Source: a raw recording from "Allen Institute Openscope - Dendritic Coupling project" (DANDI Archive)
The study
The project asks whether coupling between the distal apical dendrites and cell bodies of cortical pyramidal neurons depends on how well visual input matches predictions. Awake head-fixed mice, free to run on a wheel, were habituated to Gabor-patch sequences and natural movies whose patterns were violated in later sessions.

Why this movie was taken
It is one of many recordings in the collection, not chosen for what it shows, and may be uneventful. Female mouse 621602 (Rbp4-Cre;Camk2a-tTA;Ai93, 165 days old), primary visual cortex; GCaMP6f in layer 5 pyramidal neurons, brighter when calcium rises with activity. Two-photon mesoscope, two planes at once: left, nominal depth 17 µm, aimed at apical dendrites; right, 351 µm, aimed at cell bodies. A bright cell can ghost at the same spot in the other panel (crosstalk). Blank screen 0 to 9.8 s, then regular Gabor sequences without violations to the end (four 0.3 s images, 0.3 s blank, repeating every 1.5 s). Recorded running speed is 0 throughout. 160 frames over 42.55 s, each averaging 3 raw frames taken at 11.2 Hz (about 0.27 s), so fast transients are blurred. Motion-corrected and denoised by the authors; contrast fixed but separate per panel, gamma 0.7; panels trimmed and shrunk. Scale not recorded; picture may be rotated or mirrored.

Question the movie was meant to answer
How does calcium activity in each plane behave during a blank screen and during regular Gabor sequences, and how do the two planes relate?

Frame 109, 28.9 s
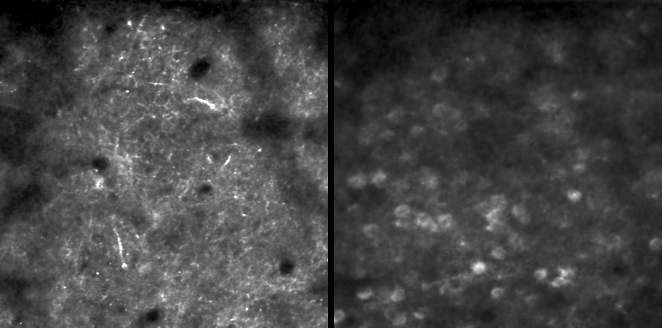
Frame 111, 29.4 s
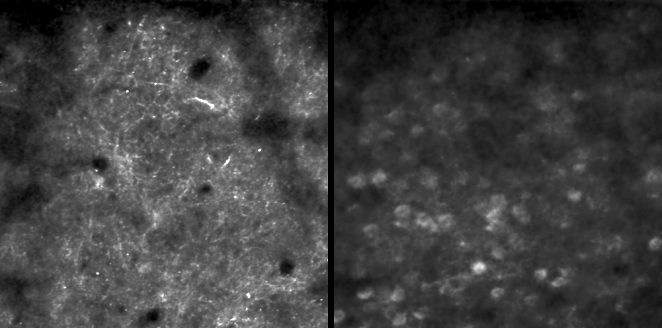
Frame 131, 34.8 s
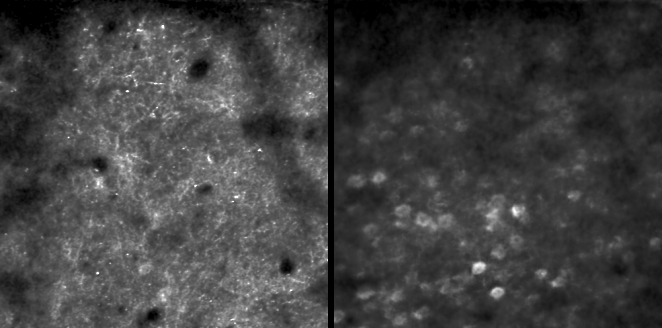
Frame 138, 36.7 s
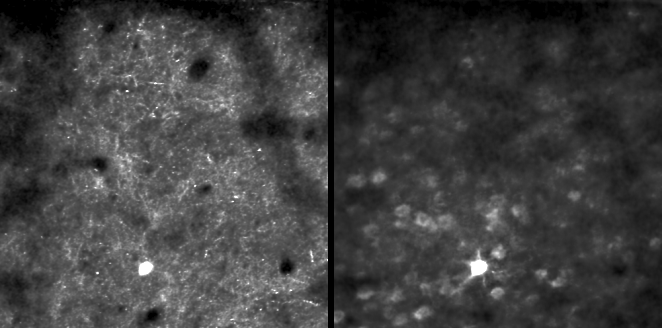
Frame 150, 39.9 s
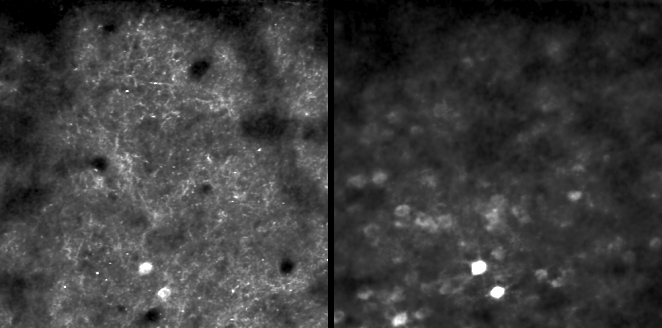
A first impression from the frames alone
The same tuft group and the same dim soma rise together three times. The hooked branch and its companion spots act as a unit at about 28.4, 35.1 and 38.0 s, and my notes record the same dim soma rising each time, with no strong event in either alone. This is the best candidate here for one layer 5 neuron seen at both ends. Its soma signal is weak while the tuft event is vivid, which might reflect a soma out of focus or a tuft-dominated event. Both are inference: no dendrite is traced, all three events fall in the busy later part, and other somata rise too.

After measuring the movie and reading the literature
Distal tuft and one cell body light together
Separate bits of dendrite near the brain surface and one blurred cell body in the deeper plane, off to the side, brightened together in all three events seen, which fits one neuron seen at both ends but does not prove it.

First, what could not be tested: no depth stack was available to trace the dendrite, and this clip holds 480 of 44,121 raw frames. That one neuron is seen at both ends is therefore an inference.

What is seen is clear. A hooked piece of layer 5 tuft and two detached spots about 50 pixels away brighten as a unit three times, at 28.4, 35.1 and 38.0 s. In the deep plane a blurred cell about 90 pixels to the side jumps in 3 of 3 of these events, by 11 to 19 times its noise, and these are its largest rises. It is the only one of 120 deep sites to do so, and no site comes close in 146 time-shifted versions. Motion, repeated frames and global brightness do not explain it, nor does crosstalk, which keeps its position. Averaging three raw frames hides any order shorter than about 0.27 s. The authors' denoising could smear timing but is not expected to create a displaced partner (inference).

How far is it from coincidence? The test that starts from this tuft is strong; the test that allows for choosing among all pairs is weaker. Ordinary correlation is at chance level there. Requiring repeated coincidence, this soma gives the three best pairs, beating 36 of 36 shifts of the whole movie only narrowly (0.40 against 0.38), and 56 of 58 within the busy late part. Outside the three events hook and soma are hardly related (0.20, background 0.15).

In two registered same-field sessions neither structure fired, so the link is neither repeated nor refuted. The search gives similar multi-event pairs in 3 of 3 other movies. One follows three of three events, but the partners lie about 195 pixels apart; another pair is 239 pixels apart. At such distances one neuron is doubtful, so coactive but different cells can look like this. I therefore put one neuron at about 65%, and coactive different neurons at about 27%.

A tuft-dominated event is not supported: up to half of the hook pixels are clipped and the cell is defocused. If anything the soma does more, with an early ramp, slower decay and a small rise at frame 154 with little in the tuft.

All this fits what is known. Francioni and colleagues (PMC6974354) found in mouse V1 that almost every layer 5 tuft event appears in the soma, while at least 40% of somatic events fade before the tuft. No paper on this dataset was found, and the predecessor study did not record both ends of one cell. What remains is a good candidate pair to trace, not a new phenomenon.

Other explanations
1. Different neurons that are coactive, including a true parent outside the plane: about 27%. For: equally tight but widely separated pairs in other movies, no trace, other cells rise at single events. Against: none of the other 119 deep ROIs follows all three.

2. Chance among many pairs: about 5%. Ordinary pair correlation is at chance, and the late-window all-pairs score is reached in 2 of 58 shifts; against, 0 of 146 shifted triplets.

3. Crosstalk between planes: about 2%. It keeps the same position, whereas these are about 90 px apart; no bright superficial structure lies over the blob. Weak same-spot signals at deep (130,75) and superficial (226,47) may be ghosts and were not used.

4. Motion, z-shift, denoising or display: about 1%. Shifts at most 0.15 px. Denoising may smear time within a plane, but would not be expected to create a displaced partner in the other (inference).

5. Shared response to the Gabor sequence is part of rival 1: peaks at about 0.6, 1.3 and 1.2 s of the 1.5 s cycle in three of about 20 cycles (inference from the caption and); not tested further.

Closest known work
PMC6974354 (Francioni 2019), opened by passages, a check: nearest. Same: awake mouse V1 layer 5, tuft and soma calcium; tuft-wide events highly correlated; almost all tuft events also in the soma; at least 40% of somatic events attenuate toward the tuft. Differs: sparse labelling, known cell identity, semi-simultaneous planes, GCaMP6s (GCaMP6f compared). Left as new: nothing in kind; only an unproven example in dense labelling.

PMC10860604 (passages): similar stimuli and mouse lines, no paired compartments.
PMC10192216 (passages): data descriptor; says many dendritic ROIs likely include segments of the same neurons.
PMC13537764 (passages): frontal layer 5 tufts and somata, correlated components merged.
PMC11677229 and PMC7001879 (abstract openings only, not opened): tuft-wide spikes in barrel cortex.

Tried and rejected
Ordinary all-pairs correlation: cannot separate any pair from chance. Nearer deep cell (126,125) as parent: rises only at frame 132. Apparent soma event in the 161-day movie, frame 99: a small elongated process near (226,45), not this cell, and the hook is silent. Graded coupling between events: not above background over the whole movie for the hook (0.20 against 0.15); spots 0.33 and 0.30, late 0.55 and 0.51 against background 0.36, suggestive only. Automatic radial widths at (240,195) and (163,291) failed and were not used. Same-spot crosstalk for the other-movie pairs: r -0.19 to 0.31, against 0.69-0.78 for the pairs, so mostly excluded.

